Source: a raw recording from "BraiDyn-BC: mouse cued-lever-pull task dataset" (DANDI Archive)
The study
Water-restricted, head-fixed mice learn over 15 sessions to pull a lever with the right forelimb within 1 s of a tone and hold it for a water drop, while the whole dorsal cortex is imaged through the intact skull.

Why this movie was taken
It is one of many sessions collected to link cortex-wide activity with behaviour; this excerpt was not chosen for what it shows and may be uneventful. Awake female VGluT1-Cre::Ai162 mouse VG1-GC#129, 173 days old, training day 13. GCaMP6s in excitatory neurons reports population calcium, not single cells. Left panel: blue-excited fluorescence, fixed contrast. Right panel: blue minus violet dF/F against each pixel's 25th percentile in this clip, -6.5% (black) to +18.9% (white), brighter = more active; some blood-flow signal remains on vessels. Olfactory bulbs top, visual cortex bottom, left hemisphere left. 0-59.4 s, 199 frames of about 0.3 s (9 raw frames averaged), so faster events are blurred. No scale. Tones (0.2 s) at 3.8 and 42.8 s, each followed by a successful pull; water at 4.3 and 43.6 s. Longer pulling bouts: 4.2-9.7, 12.8-15.9, 36.3-38.4, 43.6-50.8, 54.6-57.3 s; licking mainly 4.2-9.7 and 43.1-49.8 s. Load-sensor body movement is highest at 14-18 s.

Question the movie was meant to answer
Does activity across the dorsal cortex change around tones, pulls, licking and other movement, and if so where and when?

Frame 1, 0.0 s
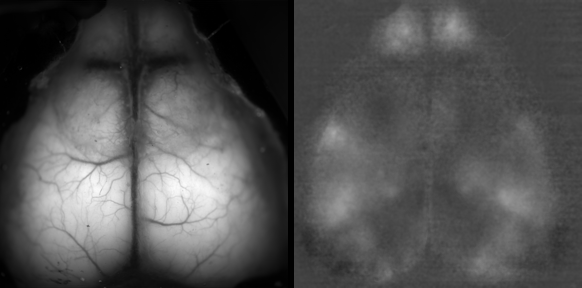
The dorsal cortex of this mouse is a sheet of linked areas: frontal motor cortex behind the olfactory bulbs, somatosensory cortex to the sides, retrosplenial cortex along the midline and visual cortex at the back. Its VGluT1-expressing excitatory neurons carry GCaMP6s. Spikes open calcium channels, calcium binds the sensor, and fluorescence rises quickly but decays over about a second, so each pixel sums cell bodies, dendrites and axons from many neurons. In a trained animal, a tone should engage auditory and motor circuits, the right forelimb is driven mainly by left motor cortex, and touch, licking and reward feed back widely. The experiment asks how these signals spread around cue, pull and water.

Now, nearly 4 s before the first tone, the cortex is awake and patchily active rather than silent. Both olfactory bulbs are elevated, possibly through sniffing. Patches are also raised in lateral and posterolateral cortex of both hemispheres, probably mouth and whisker somatosensory areas, with a further spot in left anterolateral cortex and weaker activity at the posterior edge. Frontal motor and retrosplenial cortex sit near their low baseline. The rough bilateral symmetry fits callosal coupling and shared sensory or arousal input; whisking is a plausible but unseen cause.

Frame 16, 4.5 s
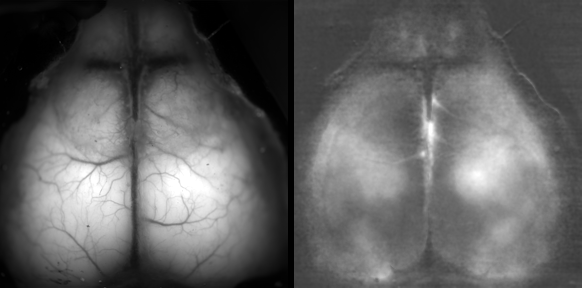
The cortex switches from a quiet-state pattern to a limb-dominated one as the mouse pulls and collects its water. Limb somatosensory cortex and the olfactory bulbs fall first, with limb cortex lowest at about 1.2-1.5 s. Between 1.5 and 3.0 s, before the tone, medial frontal and then retrosplenial cortex rise on both sides, with lateral and posterior visual areas mainly on the right, while limb cortex already creeps back and the bulbs stay low. This resembles the spontaneous opposition of midline and sensorimotor networks known in awake mice.

By about tone onset the midline activity has collapsed. Limb cortex, mainly the right, has risen modestly by 3.6 s, too early to be a cue response and perhaps reflecting small movements or anticipation, then sags at 3.9 s. The steep surge comes only at 4.2 s, as the lever moves 0.4 s after the tone, so cue and movement cannot be separated. At 4.5 s, during pulling and licking, both limb areas are strongly active and lateral cortex is raised, probably combining touch, proprioception and motor feedback. The right side is stronger, most clearly medially in probable hindlimb cortex, although the pulling forelimb projects mainly left, which suggests bracing or whole-body movement. Bright midline vessels and skull edges indicate brain motion or blood flow, not midline neuronal firing.

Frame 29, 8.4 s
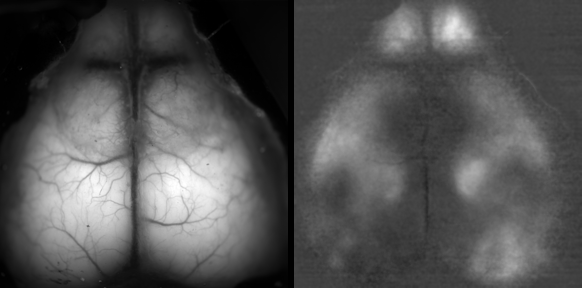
The cortex responds most strongly to the start of the action, then narrows to a few areas while pulling goes on and licking lasts to 7.9 s. Both limb areas and the lateral cortex peak at about 5.1 s and fall by 6.6 s, so their neurons may be driven mainly by movement onset and first water contact, then adapt; residual blood-flow signal could deepen the fall. What persists is a compact medial limb focus, strongest on the right and probably hindlimb cortex, as expected from postural support, and anterolateral cortex on both sides, probably serving mouth and tongue.

The olfactory bulbs rise from about 5 s and stay high, peaking roughly a second after the limb areas, perhaps through sniffing around the water. From about 7.8 s right posterior visual cortex holds or strengthens slightly while the left sinks to baseline; the cause is unclear. Medial frontal cortex becomes quiet. From 6.6 s the midline signal flickers on and off within a few tenths of a second during continued licking, which favours brain displacement over slow blood flow.

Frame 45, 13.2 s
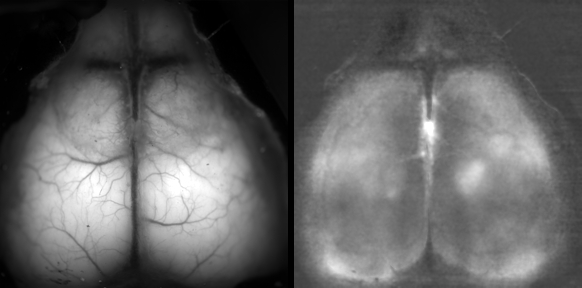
Excitatory activity across the dorsal cortex subsides when the reward bout ends, then re-engages with a pull that has no tone or water. Lateral and frontolateral cortex rises on both sides at 9.0-9.9 s, after licking resumes at 8.7 s, then falls steeply by 10.8 s once licking and pulling have stopped at 9.7 s, so renewed mouth movement is a likely driver. The medial limb foci fade more slowly, and by 12.3 s the clearest activity is in posterior visual cortex, now strongest on the left rather than the right. The olfactory bulbs decline from 10.5 s, after licking stops, consistent with less sniffing.

Left posterior cortex strengthens further at 12.6 s, around the first lick contact at 12.7 s. By 12.9-13.2 s, as the lever moves at 12.8 s, the right limb focus, a smaller site lateral to it (probably forelimb cortex) and lateral and frontal cortex rise together. Pulling, licking and their sensory feedback can therefore recruit much of this pattern without cue or reward. The bright midline returns with this movement, again suggesting brain displacement, which may also inflate the diffuse rise.

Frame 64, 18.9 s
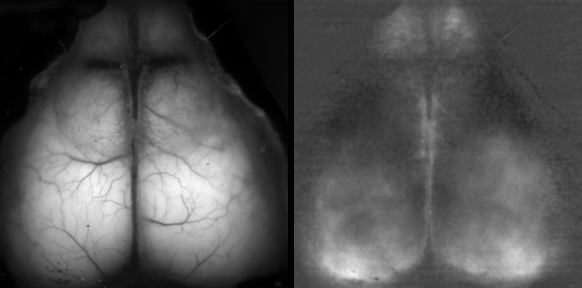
The limb somatosensory cortex stays engaged by body movement rather than by the lever alone. At 14.1 s limb, lateral and frontolateral areas are active together on both sides. By 15.0-16.2 s frontal and posterior activity has dropped, while the limb foci broaden into large, nearly symmetrical patches. These outlast the main pull's end at 15.9 s, remain strong at 17.1 s, when the lever moves briefly again, and fade by 18.0 s, matching the period of greatest body movement. Proprioception and touch from all four limbs and the trunk probably sustain them, more than GCaMP6s decay could.

The olfactory bulbs switch on between 13.2 and 14.1 s, about a second after limb cortex and during the lick contacts of 12.7-13.6 s. They stay high through 18.3 s, long after those licks and without water, then drop. Movement-linked sniffing or arousal therefore becomes likelier than the earlier water-related explanation.

Posterior visual cortex is low during sustained movement, returns first on the right at 18.0 s and is bilateral by 18.3 s, as limb activity ends. This alternation resembles a network switch, though locomotion often raises visual activity in other mice. Frontolateral cortex ends darkest, reflecting reduced firing or residual blood-flow signal.

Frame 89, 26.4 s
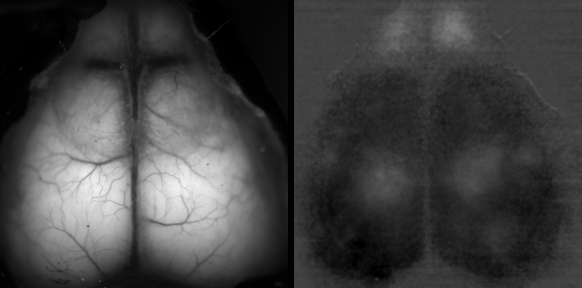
Without a tone or water, the cortex moves through distinct patterns in step with three short lever pulls. Limb and lateral somatosensory cortex surge on both sides during a pull at 19.1-19.9 s with a lick at 19.4 s, peaking at about 19.5-19.8 s, and have largely faded by 21.3 s. A smaller limb rise accompanies the pull at 22.7-23.2 s. Brief movements of limbs and mouth are therefore enough to recruit the earlier pull-onset pattern. The olfactory bulbs peak at 20.1 s and drop by 21.9 s, then rise modestly after the second pull, so they trail limb cortex by roughly half a second to a second, as expected if movement leads into sniffing or arousal.

Posterior visual cortex remains raised beside limb activity at 20.1 and 22.8 s, which weakens my earlier idea of a strict switch between them. By 24.0 s activity has narrowed to weak limb foci and a left anterolateral spot. At 24.9 s visual, retrosplenial and medial frontal cortex flare on both sides while limb cortex is low, just before the third pull at 25.1-25.5 s, repeating the midline state before the first trial. The flare shrinks within 0.3 s, faster than GCaMP6s usually decays, and coincides with a slight brain shift that may exaggerate it. By 26.4 s most cortex is dark except weak limb foci, probably reflecting widespread reduced firing, perhaps deepened by blood flow.

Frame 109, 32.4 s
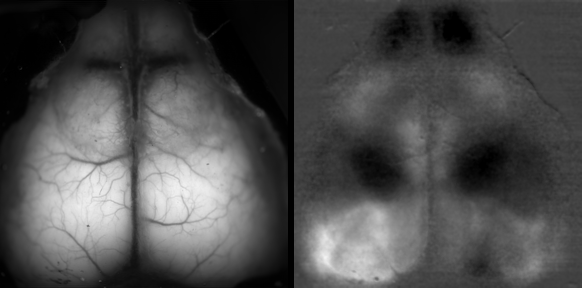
Excitatory activity moves through several opposing patterns, interrupted by two short uncued pulls, and ends in a strong posterior state. At 27.3-28.2 s medial frontal and retrosplenial cortex rise on both sides while limb areas and visual cortex, at first most on the left, are low. Retrosplenial and visual cortex rose together before the first tone, but here they separate, so they are not one fixed network. Small sites at the posterolateral margins, probably auditory or temporal cortex, are active at 27.9-28.5 s; no tone is recorded.

As the lever moves at 28.3-28.6 s the midline state gives way to anterolateral cortex on both sides, probably mouth areas, at 28.5-29.1 s, though limb cortex only returns to about baseline. The midline vessel signal at 28.5 s again suggests movement-linked brain displacement. After another touch of the lever at 29.7 s, limb areas and a band toward anterolateral cortex recover modestly by 30.3 s. They then give way to frontolateral and visual patches at 31.5 s. By 32.4 s limb areas are deeply low and left visual cortex, probably including higher visual areas around its primary field, is far stronger than the right. Unequal visual input or internally generated activity could explain this asymmetry.

The olfactory bulbs are low with both midline-active patterns and high between them, perhaps tracking changes in sniffing or arousal.

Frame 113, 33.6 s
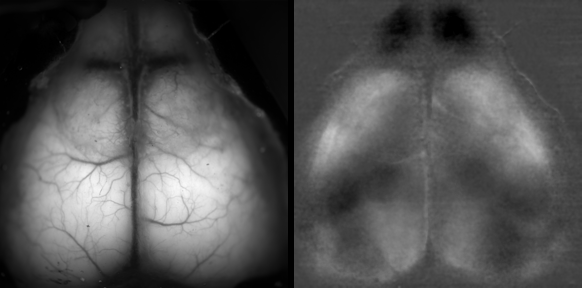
The cortex hands activity from the back to the front within about a second as the mouse starts a short lever pull, at 33.4-33.8 s, with no tone or water. Visual cortex peaks on both sides at 32.7 s, still strongest on the left, so its asymmetry is one of strength rather than strict one-sidedness. By 33.3 s the primary visual fields have dropped to near baseline, leaving modest activity in retrosplenial and adjoining medial visual cortex. That fall is rapid for GCaMP6s, and the peak coincides with a slight brain shift, so displacement may have exaggerated it.

Frontolateral cortex strengthens from 33.0 s, just before the lever moves, and by 33.3 s a nearly symmetrical band extends into anterolateral cortex, probably joining frontal motor and mouth somatosensory areas. Its timing fits preparation and onset of the pull, perhaps with a facial movement. Limb areas stay low until 33.3 s, then return only to about baseline or a little above at 33.6 s as posterolateral cortex, possibly whisker-related, becomes lowest. A short pull can thus engage frontolateral more than limb cortex. The olfactory bulbs remain low, so they do not follow this frontolateral activation.

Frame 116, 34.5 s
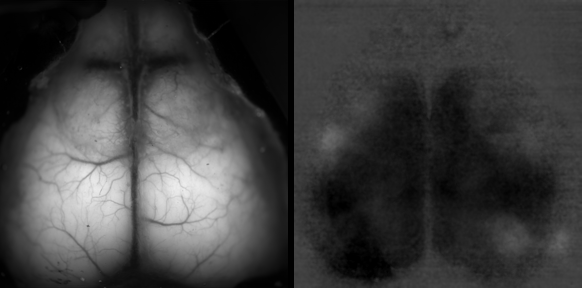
Excitatory activity now ebbs across most of the dorsal cortex as the short uncued pull ends at 33.8 s. The frontolateral band fades from 33.6 s and by 34.2 s has shrunk to two anterolateral foci, probably mouth somatosensory cortex; by 34.5 s the left one is clearer. Loss of the brief movement-related drive, followed by GCaMP6s decay, could explain this. Medial frontal cortex darkens by 34.2 s, and limb, retrosplenial and most posterior cortex follow by 34.5 s, resembling the low state at 26.4 s but without its limb foci. Delayed blood inflow after the preceding activity may deepen the low.

The right posterior side is an exception: at 34.5 s a weak patch lies in lateral visual cortex and a second at the posterolateral margin, beyond visual cortex and probably auditory or temporal. Left visual cortex, dominant two seconds earlier, is among the lowest areas. The two sides can therefore differ in either direction; adaptation or residual blood-flow signal on the left could contribute. The olfactory bulbs rise from deeply low to near baseline as the cortex falls, so they do not share this decline.

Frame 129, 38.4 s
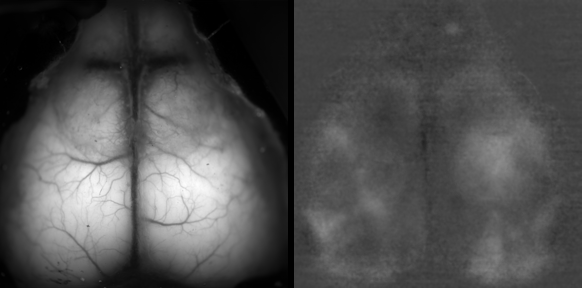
The midline network takes over again as limb cortex falls silent, and this time a pulling bout begins without restoring limb activity. Both limb areas sink deeply by 35.1 s, before medial frontal and retrosplenial cortex rise on both sides from 35.7 s, so loss of limb drive may precede the midline state. The olfactory bulbs are low again, strengthening their link with this state, perhaps through calmer breathing.

The bout starts at 36.3 s, while the midline state is at its height, as earlier short pulls followed midline activity at 24.9 and 27.9 s. Limb cortex climbs only part of the way by 36.6 s and is deeply low again at 37.2 s, most clearly on the left, opposite the pulling forelimb. Lever movement alone therefore does not guarantee the earlier pull-onset pattern; a slow or held pull with body movement only near its session average may engage few neurons, and residual blood-flow signal could deepen the low.

By 37.8 s the midline state has faded and a small right focus appears, probably forelimb cortex. It broadens across right limb cortex by 38.4 s as pulling ends, with visual activity mainly on the right, suggesting release or a posture shift.

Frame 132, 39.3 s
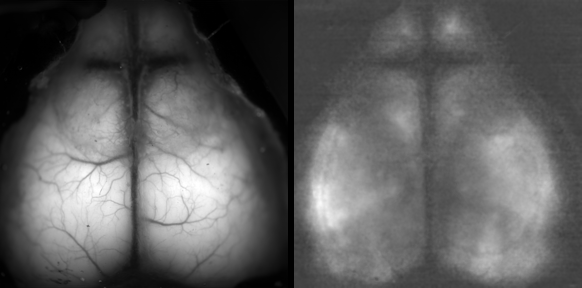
Lateral cortex abruptly joins the limb activity left by the last pull, with no tone or water and the lever still. Right limb cortex, centred on the probable forelimb area, strengthens at 38.7 s and holds its level, but from 39.0 s it is overtaken as lateral cortex surges on both sides. The strongest response is at the left posterolateral edge, probably whisker somatosensory cortex; the more posterior probable auditory margin stays close to baseline. Right visual cortex, both olfactory bulbs and a left medial frontal patch, weaker on the right, rise at the same time.

Whisking and sniffing are often coupled in mice, and medial frontal cortex includes whisker motor areas, so a bout of active sensing after lever release could explain the combination; neither behaviour is visible here. An unrecorded sound is another possibility, though the quiet auditory margin gives it little support.

Midline vessels darken at 39.0 s and largely recover by 39.3 s, suggesting brief brain displacement. The cortical pattern persists, favouring neuronal firing, although displacement may still exaggerate the striped lateral edge. Medial frontal cortex rises here with only a weak retrosplenial partner, so it can join more than one network.

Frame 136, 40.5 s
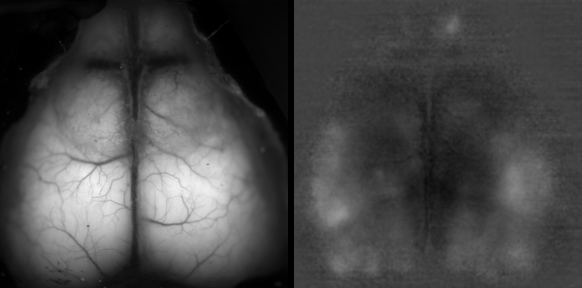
Lateral cortex holds its activation for nearly a second and then loses it, after its medial frontal partners. A brief lever contact at 39.6 s falls on this plateau, so limb contact may help sustain it. The right side strengthens a little further to 39.6 s without quite matching the left, and both lateral patches end sharply at the border with posterior cortex, as expected of the whisker barrel field. Small medial frontal patches on both sides, stronger on the left, rise with them but are already fading at 39.6-39.9 s, which fits whisker motor cortex marking the start of active sensing. The persistence suggests continued drive, such as a bout of whisking, and makes a single brief sound less likely, though whisking remains unseen.

Between 39.9 and 40.5 s the activity shrinks to a left posterolateral and a right lateral focus, while limb, frontal and especially retrosplenial cortex fall low. Firing has probably dropped widely, with delayed blood inflow perhaps deepening the low. Visual cortex is relatively spared. The olfactory bulbs outlast the frontal patches, and by 40.5 s only a small right focus remains, so the bulbs and cortex separate again.

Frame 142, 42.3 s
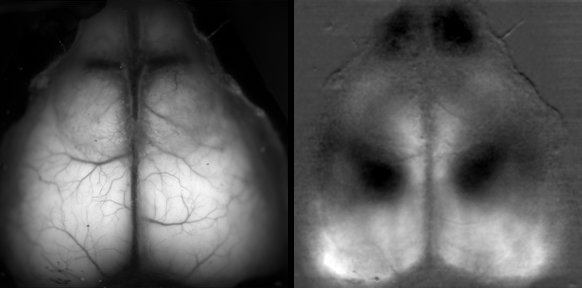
The cortex settles back into its midline state in the last seconds before the second tone, then visual cortex activates strongly, still about half a second too early for the tone to be the cause. The lateral foci, probably whisker cortex, are gone by 41.1 s, while limb cortex on both sides sinks to a deep low and the olfactory bulbs fall with it. Medial frontal and retrosplenial cortex then rise on both sides from 41.4 s. This broadly repeats the pattern before the first tone, but similar states also came shortly before the uncued pulls at 25.1, 28.3, 33.4 and 36.3 s, so cue prediction alone is unlikely. Quiet waiting, lowered sensorimotor drive or preparation for the next pull fit better; in other mice, motor cortex is inhibited and body movement declines before self-initiated lever pulls (PMC9671502).

Frontolateral cortex joins briefly, peaking near 41.7 s. The primary visual fields stay low through 42.0 s as retrosplenial and medial visual cortex strengthen, then most visual cortex rises by 42.3 s. An eye movement or arousal change could recruit it. Sharpened vessel and skull edges suggest displacement, which may exaggerate this jump, but limb cortex stays low and the bulbs stay dark, so activity has not risen everywhere.

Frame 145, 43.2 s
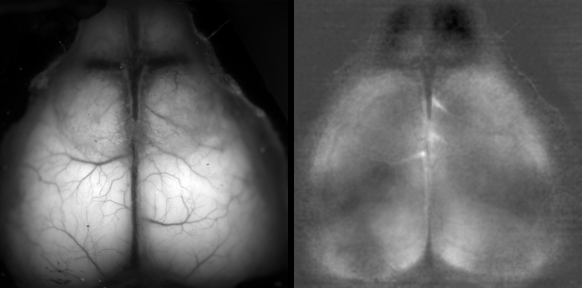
The cortex leaves its quiet midline and visual state and prepares for action around the second tone. The handover probably begins before or right at the sound: by 42.6 s frontolateral cortex strengthens on both sides while visual activity starts to ebb, much like the back-to-front shift before the uncued pull near 33 s. By 42.9 s, around the tone, the primary visual fields have fallen, but both limb areas are still deeply low.

Only at 43.2 s does limb cortex rise abruptly to near baseline or slightly above, as a frontolateral band extends down both lateral margins, probably motor and mouth somatosensory cortex engaging as licking starts at 43.1 s and before the lever bout is logged. As in the first trial, the main limb rise follows the tone by about 0.4 s, so cue-triggered movement is a plausible driver, though lick onset comes with it. Bright midline vessels indicate displacement, which may inflate the jump. Left limb cortex still lags despite the right-forelimb task.

Posterolateral cortex stays low, and its probable auditory margin does not rise at the tone, giving no clear auditory response, though 0.3 s averaging could hide one. The olfactory bulbs have barely begun to recover.

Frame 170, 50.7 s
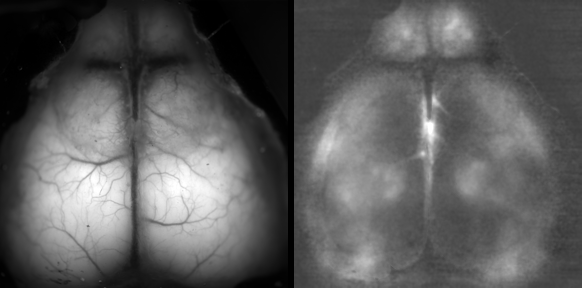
The rewarded pull recruits sensorimotor cortex strongly, then activity contracts while licking and pulling continue, repeating the first trial's sequence. Frontolateral and lateral cortex is already well up at 43.5 s, as the lever moves and water arrives, and at 44.1-44.4 s is intensely active on both sides, probably motor, forelimb and mouth areas, with the left lateral field strongest. Much of this fades by 46.8 s, consistent with a response to action onset and first water contact that then adapts. The olfactory bulbs go from dark to active by 44.4 s and outlast it, again in step with the reward bout.

Visual cortex falls deeply by 46.2-47.1 s, most on the left; reduced firing is plausible, though delayed blood inflow after its pre-tone activity could contribute. It recovers by 48.3 s, and patches rise on both sides by 50.7 s, after the main licking ends.

The medial limb foci, probably hindlimb cortex, persist, strengthen again at 48.9-49.5 s, right more than left, then weaken by 50.7 s, suggesting renewed postural adjustment. Left anterolateral cortex rises again at 50.4-50.7 s, around the last lick contacts (50.6-50.8 s) as pulling ends, as expected of mouth cortex. Medial frontal cortex stays quiet beside displaced midline vessels.

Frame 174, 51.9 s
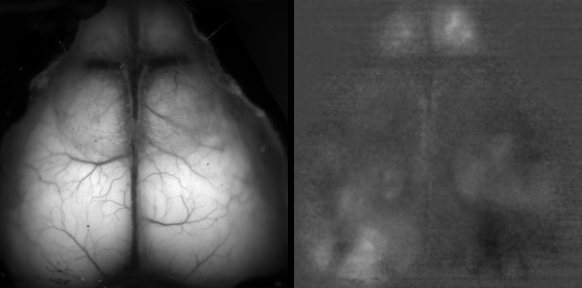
Sensorimotor cortex winds down as the second rewarded pull and its last licks end at 50.8 s, much as it did after the first reward bout. The medial limb foci hold at 51.0 s, perhaps reflecting touch and posture as the lever is released. They then fade with the lateral and frontolateral bands to near baseline by 51.9 s. This gradual, shared decline fits loss of movement drive followed by GCaMP6s decay. The midline vessel signal vanishes within 0.3 s of 50.7 s, again favouring displacement over firing.

Visual cortex follows its own course: at 51.0-51.3 s the right posterior patch strengthens while the left holds, then the right collapses below baseline and the left patches, after a dip, are distinct again at 51.9 s. Unequal visual input or internal activity could explain the split, with residual blood-flow signal deepening the right-sided low.

The olfactory bulbs drop at 51.0 s, then recover, right more than left, as most cortex falls, so resumed sniffing is possible even without licking.

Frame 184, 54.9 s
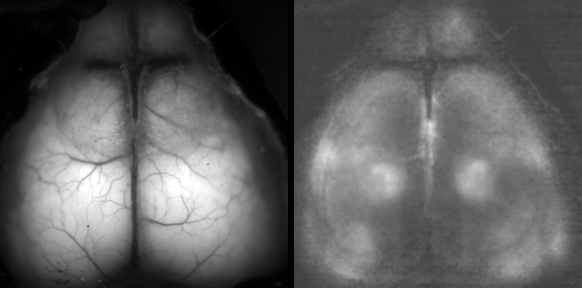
Limb cortex re-engages twice after the reward bout, first with a brief lever pull and lick and then with a longer uncued pull. At 52.2-52.5 s, as the lever moves (52.2-52.4 s) and the tongue touches the spout (52.3 s), the medial limb foci, probably hindlimb cortex, rise on both sides with a diffuse lateral increase. The lateral part fades by 53.4 s while the foci persist, then weaken by 54.3 s. A postural adjustment outlasting the pull is likely, and the intermittent midline vessel signal supports some brain displacement.

A compact left anterolateral focus, probably mouth or face somatosensory cortex, appears by 54.0 s and sharpens by 54.3 s, between lick contacts at 53.4 and 54.5 s and before the bout begins at 54.6 s. Mouth movement or preparation could drive it. By 54.9 s nearly symmetrical limb foci, frontolateral bands and anterolateral cortex are active, resembling the uncued pull at 13.2 s, which also began with licking, and unlike the one at 36.3 s, which did not. So cortical recruitment varies between pulls, though displacement may inflate this jump.

Visual cortex, deeply low on the right at 52.8-53.1 s, now rises on both sides with limb cortex, again arguing against strict opposition. The right posterolateral margin, probably auditory or temporal cortex, also lights at 54.6-54.9 s without a recorded tone. The olfactory bulbs weaken, the left more than the right.

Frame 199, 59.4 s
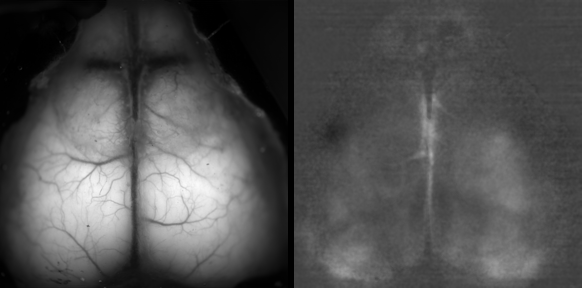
Somatosensory cortex moves from a focal to a broad response during this uncued pull, then shuts down after it ends. By 55.8 s the frontolateral and anterolateral activity of pull onset has weakened, while the limb foci persist and both olfactory bulbs switch on strongly. By 56.4-57.0 s right limb activity spreads across lateral cortex to a sharp posterior border, probably including the whisker barrel field, with a weaker left counterpart. Bracing of the left limbs and whisking with sniffing could explain this right-sided recruitment, though neither is visible.

Activity remains broad at 57.9 s, 0.6 s after the pull, and collapses by 58.8 s together with the bulbs. Continued movement and GCaMP6s decay may both contribute. This resembles the sustained movement at 14-18 s, again without cue or reward.

By 59.4 s visual patches stand out on both sides beside weak right lateral activity, as limb drive ends. Midline vessels stay bright, so displacement or blood flow can outlast the pull.

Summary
The dorsal cortex works as linked areas whose excitatory neurons are driven by movement, sensory feedback and internal state. VGluT1 neurons' GCaMP6s reports their summed calcium, smoothed over about a second. Between movements, medial frontal and retrosplenial cortex, often with visual cortex, repeatedly rose while limb cortex was low (peaks at 2.4, 24.9, 27.9, 32.7, 36.0 and 42.3 s); each time a lever pull followed within 2 s. Both rewarded pulls recruited limb, lateral and frontolateral cortex broadly (4.5-5.1 and 44.1-44.4 s). Activity then narrowed to medial limb foci, probably hindlimb cortex, and anterolateral cortex, probably mouth areas, while pulling and licking continued. Uncued pulls with licks at 13, 19 and 55 s recruited much the same areas. Short pulls elsewhere recruited less: mainly anterolateral (28.5-29.1 s) or frontolateral cortex (33.3 s), and the bout at 36.3 s began with limb cortex low. Strong body movement sustained bilateral limb activity at 15-17 s. Probable whisker cortex was active at 39-40 s around lever release. The olfactory bulbs rose and fell with limb cortex, about 0.6 s later, perhaps with sniffing.

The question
Partly. Activity clearly changes around pulls, licking and body movement: limb, lateral and frontolateral cortex rise at onset (4.2-5.1, 12.9, 19.5, 43.2-44.4, 54.6-54.9 s), and limb cortex stays active with movement (15.0-17.1 s). Most rises between the trials coincide with short pulls or licks. Cue effects are not separable. After both tones the main limb rise came about 0.4 s later, together with the pull (4.2 s) or the first lick (43.2 s); a smaller rise on the right preceded the first tone, and no auditory response stood out. Uncued pulls show that cue and reward are unnecessary, while 37.2 s shows that a pull is insufficient. Two trials, 0.3 s averaging, overlapping behaviours, brain displacement and residual blood flow limit attribution.

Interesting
1. Midline-active, limb-low states precede about half of the pulls, cued and uncued, more often than randomly shifted times would give; three other recordings, two of them from this mouse, show the same order. In other mice motor cortex is inhibited and movement declines before self-initiated pulls (PMC9671502). The state could prepare a pull or simply mark quiet waiting. Confidence is good for the order, low for the cause. The visual flares at 24.9, 32.7 and 42.3 s coincide with slight brain shifts, so their size is less certain. Compare equally still periods that do and do not end in a pull, with eye and pupil tracking.

2. The olfactory bulbs follow limb cortex by about 0.6 s (correlation about 0.9) and are low in midline states (36.0, 42.3 s). Sniffing gives small responses across the bulb even without odour in other awake mice (PMC3610170), so breathing linked to movement, or arousal, could set their level; confidence is high for the association in this clip, low for the cause. Record respiration and pupil size, and test whether nasal occlusion abolishes the bulb changes.

3. The medial limb focus, probably hindlimb cortex, is often stronger on the right (4.5, 47.4, 57.0 s), although the right forelimb pulls, while probable forelimb cortex is nearly even or slightly left-biased during both rewarded bouts. The bias was not consistent in two earlier sessions of this mouse. Left-sided bracing on this day could cause it; confidence is moderate for the asymmetry, low for the cause. Track all four limbs on video, average many pulls, and compare with left-forelimb training.

